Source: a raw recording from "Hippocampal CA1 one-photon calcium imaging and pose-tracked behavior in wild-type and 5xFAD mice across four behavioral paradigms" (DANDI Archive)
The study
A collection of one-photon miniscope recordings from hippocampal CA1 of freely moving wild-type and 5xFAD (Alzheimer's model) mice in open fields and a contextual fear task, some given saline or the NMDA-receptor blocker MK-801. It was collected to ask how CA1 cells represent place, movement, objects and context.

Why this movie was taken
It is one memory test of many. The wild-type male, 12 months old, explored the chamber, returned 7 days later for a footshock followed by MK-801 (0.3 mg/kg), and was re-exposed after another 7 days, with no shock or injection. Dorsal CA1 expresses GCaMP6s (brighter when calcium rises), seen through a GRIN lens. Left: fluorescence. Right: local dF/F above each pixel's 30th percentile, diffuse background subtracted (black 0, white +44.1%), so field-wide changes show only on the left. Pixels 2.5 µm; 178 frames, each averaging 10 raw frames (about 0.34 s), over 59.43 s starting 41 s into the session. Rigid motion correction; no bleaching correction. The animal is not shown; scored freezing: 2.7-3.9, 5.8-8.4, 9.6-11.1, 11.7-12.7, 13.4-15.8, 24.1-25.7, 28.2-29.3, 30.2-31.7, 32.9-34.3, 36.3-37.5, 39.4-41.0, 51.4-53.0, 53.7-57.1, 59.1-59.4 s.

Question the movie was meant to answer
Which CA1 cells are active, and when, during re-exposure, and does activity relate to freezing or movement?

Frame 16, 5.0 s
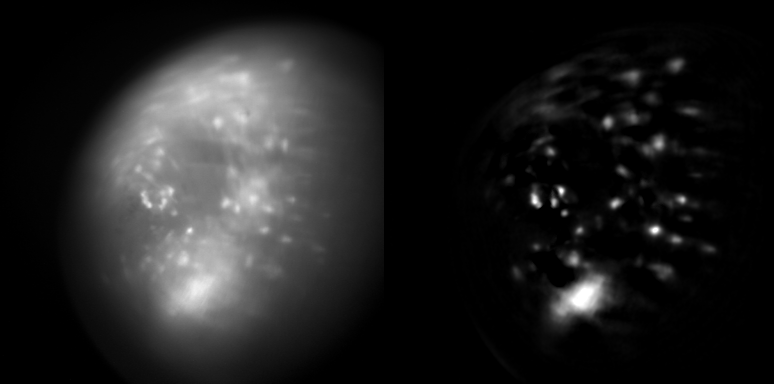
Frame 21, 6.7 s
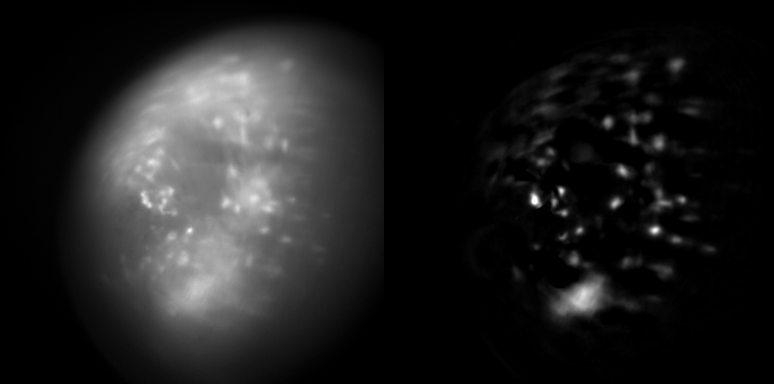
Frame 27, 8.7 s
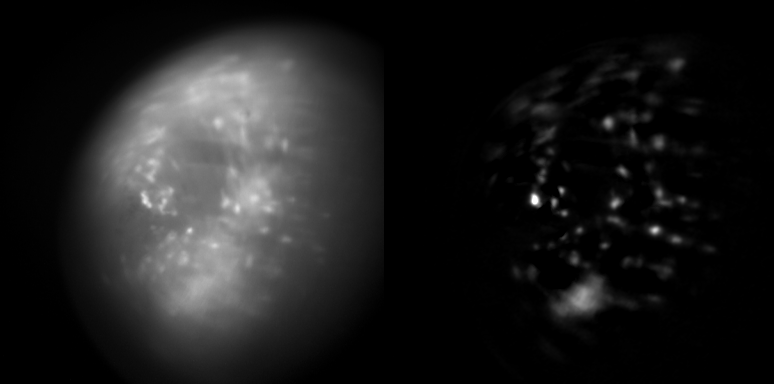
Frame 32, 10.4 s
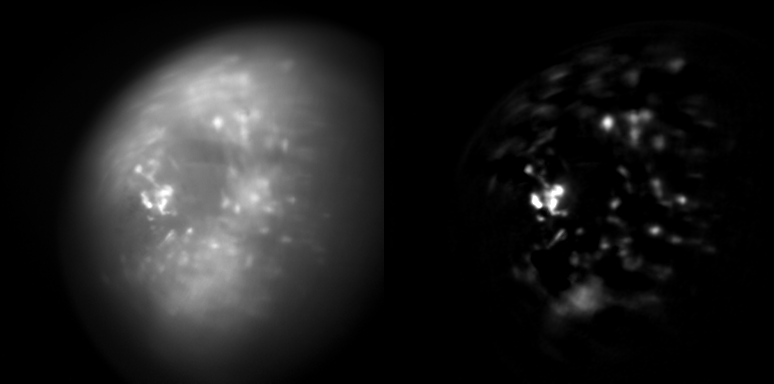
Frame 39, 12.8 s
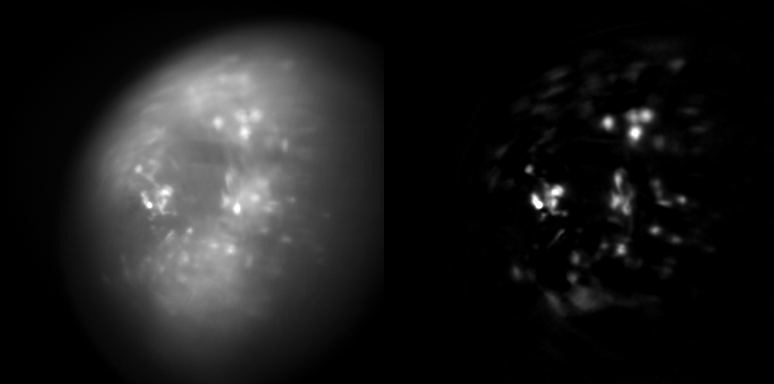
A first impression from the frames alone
Very few cells start a new calcium rise just after freezing ends. My notes counted only 3 of 166 rises in the first 0.7 s after a bout ended. Thirteen bouts end before the movie does, giving about 9 s of such time. At the non-freezing rate in the notes (2.3 per s), about 21 rises would be expected. The gap is larger than the modest freezing/non-freezing ratio and could partly produce it. A brief pause in recruitment at movement re-initiation, for example through interneuron drive, is a guess. Movement blur, detector rules, or GCaMP6s lag assigning spikes to the previous bout could also make the gap.

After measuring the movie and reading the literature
Fewer brain cells switch on as freezing ends
In one mouse, fewer hippocampal cells than usual began a calcium rise in the moments after 12 of 13 freezing bouts; a second mouse hinted at the same over four bouts, and two other mice did not show it.

In mouse F34 fewer CA1 sources than usual began a calcium rise just after freezing ended: 12 of 13 bout ends lie below the non-freezing mean, where 52% of other windows do (p=0.003). Three limits come first. The needed test, deconvolution of the 30 Hz recording over whole sessions, could not be run, and a crude NNLS version showed no dip, although it overfitted badly. Two of three other fear-test mice, F53 and F12, do not show it. And I chose the lag after seeing the profile.

In the two 0.34 s frames after the frame holding the bout end there were 0.77 rises per frame, against 2.23 in other non-freezing frames and 2.55 in freezing; strictly thresholded, 0.35 against 1.15 and 1.38. After correcting for lag choice, permuted bouts gave so low a trough in 0 of 3000 and 1.3% of cases. It holds in both halves of the bout list, on both sides of the field, in the right panel and in decay-corrected residuals. The first reader's size is too large: in the exact 0-0.7 s window the shortfall is 37%, not 3 against 21.

The trough lies below the ordinary moving rate, so it is not just freezing against movement, and frames with similar prior activity give 2.57 rises. Motion is the obvious worry: residual shift peaks in the same frames, and shift correlates with downward steps across the clip. But making such a dip by blur needs about 1.5-2 px, which would cut sharpness by 19-29% and be followed by a rebound; neither is seen. Inserted transients are detected there as often as elsewhere at three sizes. Motion faster than the 10-frame average is tested only by that simulation. Indicator lag could displace the trough by about a frame.

F26 looks similar, 4 of 4 ends, but not after lag selection (p=0.07-0.15). F34's open-field clip leans the same way over three ends without significance. No general rule follows.

Seen: fewer detected rises around bout ends in one mouse, perhaps two. Untested: spiking, interneurons, ripples, and any role of fear, memory or MK-801. The nearest paper opened, PMC13400744, shows ripples falling about 70% and theta rising when resting mice become active; PMC12517686 shows lower CA1 rates in locomotion than immobility. What is left as new is the brief undershoot at freezing ends. The record does not report it, no source paper was found, and my searches found no such measurement.

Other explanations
1. Blur or focus shift at movement re-start (about 0.07). For: shift peaks there; across the clip shift correlates with downward steps (r=0.36); around 19 other non-freezing shift peaks the next frame is somewhat low (1.68), though the peak frame and the one after are high (3.16, 3.26). Against: the blur simulation and shift-matched non-freezing frames, 2.25 rises/frame.
2. Indicator lag or spiking credited to the previous bout, as whole cause (about 0.13). For: rates are high about 1 s before the end. Against: lag moves a trough but should not make one below both the freezing and moving rates. Not resolved at 0.34 s frames; errors in freezing scoring or synchrony also untested.
3. Generally lower recruitment when moving (about 0.03): ordinary non-freezing rate is 2.23 against 0.77.
4. Lull after a burst or decay masking rises (about 0.05): frames with matched prior activity give 2.57, AR(1) correction keeps 0.54-0.60.
5. Chance or place (about 0.12): post hoc lag, non-independent sources, failure in F53 and F12; against, p=0.013 after lag selection. Position is unknown here.

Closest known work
Nearest: PMC13400744 (opened). Head-fixed mice; on passing from quiet to active immobility, CA1 ripple rate falls about 70% and theta rises; in-field place-cell firing rises about 1.7-fold, out-of-field does not rise. Same: a CA1 change at an arousal transition. Differs: no freezing end and no population undershoot in the passages read. Left as new: a sub-second dip in cell recruitment at freezing ends, below the moving rate, in one mouse.
PMC12517686 (opened): CA1 pyramidal rates 4.2 Hz in immobility, 2.8 Hz in locomotion. Differs: steady states.
PMC10598272 (opened): reuniens axons in CA1 ramp up in freezing and down before it ends. Differs: thalamic axons.
PMC6608968 (opened): CA1 calcium correlates with freezing in 10 s bins; too coarse.
PMC13309282 (opened): dCA1 cells tagged in or outside freezing; no offset-aligned rate in passages read.
PMC12405281 (opened): 5xFAD miniscope fear conditioning; no offset alignment in passages read.
PMC12219470 (opened): freezing not mentioned.

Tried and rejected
- NNLS deconvolution: no dip in F34 (1.03-1.05; p=0.34). Judged uninformative because it put 14 to 42 'spikes' per source in a minute and preferred the shortest decay allowed; it still counts as a test not passed.
- Lag selection in other movies: F26 p=0.152 and 0.074; F34 open field 0.565 and 0.985; F53 0.997 and 0.975; F12 0.989 and 1.0.
- Per-end counts against the base rate: F26 4 of 4, p=0.055 and 0.042; F53 4 of 7 and 3 of 7; F12 3 of 4; open field 3 of 3 and 2 of 3, p=0.31 and 0.68.
- Pooling: three other fear mice 0.70, p=0.072; with F34's open field 0.61, p=0.016, which is not independent of F34.
- Not run: 30 Hz data, full sessions, saline animals with freezing (F20 has none and was not opened), position.
- Data preparation: averaging 10 raw frames could hide fast motion, tested only by simulated blur; the 59 s excerpt gives 13 ends; the display's diffuse subtraction is not the cause, since the left panel shows it too, but my own high-pass also removes diffuse signal.

